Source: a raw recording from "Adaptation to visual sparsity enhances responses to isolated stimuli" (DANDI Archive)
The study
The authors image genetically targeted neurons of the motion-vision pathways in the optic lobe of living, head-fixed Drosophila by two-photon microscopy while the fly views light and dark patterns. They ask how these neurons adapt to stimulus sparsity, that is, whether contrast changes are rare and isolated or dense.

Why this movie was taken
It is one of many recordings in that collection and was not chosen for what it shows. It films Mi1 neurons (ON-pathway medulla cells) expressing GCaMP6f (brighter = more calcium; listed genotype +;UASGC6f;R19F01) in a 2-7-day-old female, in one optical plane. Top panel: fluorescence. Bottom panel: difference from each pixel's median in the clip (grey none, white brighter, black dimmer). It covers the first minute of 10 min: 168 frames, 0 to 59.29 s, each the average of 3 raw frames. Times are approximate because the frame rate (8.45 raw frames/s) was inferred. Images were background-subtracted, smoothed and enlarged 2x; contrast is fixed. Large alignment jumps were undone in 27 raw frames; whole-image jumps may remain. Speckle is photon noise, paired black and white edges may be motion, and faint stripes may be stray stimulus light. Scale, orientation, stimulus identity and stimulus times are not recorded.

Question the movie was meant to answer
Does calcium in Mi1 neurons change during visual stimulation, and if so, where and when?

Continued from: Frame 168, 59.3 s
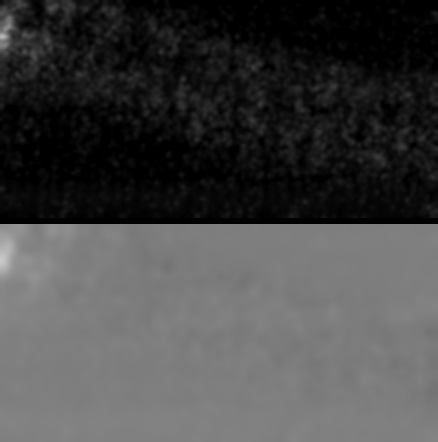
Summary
Mi1 neurons carry ON signals column by column through the medulla. From other work, brightening quiets L1, lifting its glutamatergic inhibition; Mi1 then depolarises, calcium enters and T4 cells are excited. GABAergic inhibition also shapes this ON response [PMC6845231]. GCaMP6f here reports that calcium in neighbouring columns' arbors.

Calcium was low at 0 s, then rose across the band by 3.6 s and cleared by 4.6 s. Shared transients recurred about every 2.0 s, near 5.5, 7.5, 9.6, 11.5, 13.5 and 15.6 s, seven in all, and then stopped. After a pause, activity became more local. Separate column groups were active at 24.9 s, followed by the middle and then most columns by 26.6 s, with peaks moving inward from one end to a boundary column at 27.3 s. Weak local activity lasted from 32.0 to 35.5 s. Staggered responses returned at 36.2–38.3 and 43.3–46.9 s, including a second local rise at 46.2 s. From 52.9 to 54.0 s activity passed from one end third to the other; at 55.4–56.4 s it began at both ends and moved inward from one until it stopped at the same boundary column. Most columns were resting at 59.3 s, with a small far-end group active. Changing light patterns probably drove this.

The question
The movie answers this largely. Mi1 calcium clearly changes: arbors go from dim at 0 s to four or five times brighter at 3.6 s, and the signal stays on neurites. Early changes span the band. Later ones involve subsets of columns, as at 24.9 s (two groups with a quieter middle), 37.3 s (a sharp-edged group) and 53.6 s (far columns rising while the leading third dims). Opposite changes in different columns are hard to explain by tissue movement, although shifts make some weak events uncertain.

Two other flies filmed over the same minute also show exactly seven band-wide transients about 2 s apart between 3 and 16 s, then a pause and large local or sweeping responses near 24–28, 36–38, 45–47 and 53–57 s. Separate brains would not share this timetable by chance, so a common stimulus programme very probably drives the calcium. Without stimulus times, the movie cannot identify which light change caused a response, measure its latency, or establish adaptation.

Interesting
1. Some columns rose again soon after earlier activity: within about 1 s at one end (36.6–37.6 s) and about 1.5 s after their peak at 46.2 and 55.4 s. Mi1 may recover quickly, or the second drive may have been stronger. I am sure of the repeats, but not of their relative drive. Paired flashes at varied intervals and contrasts would test recovery.

2. Activity ended or began at one and the same column in several responses (25.9, 27.3, 37.3 and 56.1–56.4 s), with arbors at both margins active together. This suggests a fixed limit in the visual field seen by these columns, with the two arbor layers of one Mi1 sharing its drive. In another fly the sweep near 56 s crosses most of the imaged band, so the limit isn't a general property of Mi1. I am moderately sure; receptive-field mapping and single-cell labelling would test it.

3. Calcium rose strongly but never dipped clearly below its typical level, which is already near the floor in this fly. In two other flies calcium starts higher and falls to about a third of its starting level, or less, just after the last shared transient, so a decrease can be seen when there is room for it. Those falls could reflect darkening or simply the end of weak drive. I am sure no clear dip was visible here, but unsure why. Voltage imaging during timed light decrements would separate these; removing GluClα from Mi1 alone may not help, because it leaves Mi1's ON responses largely intact [PMC6845231].

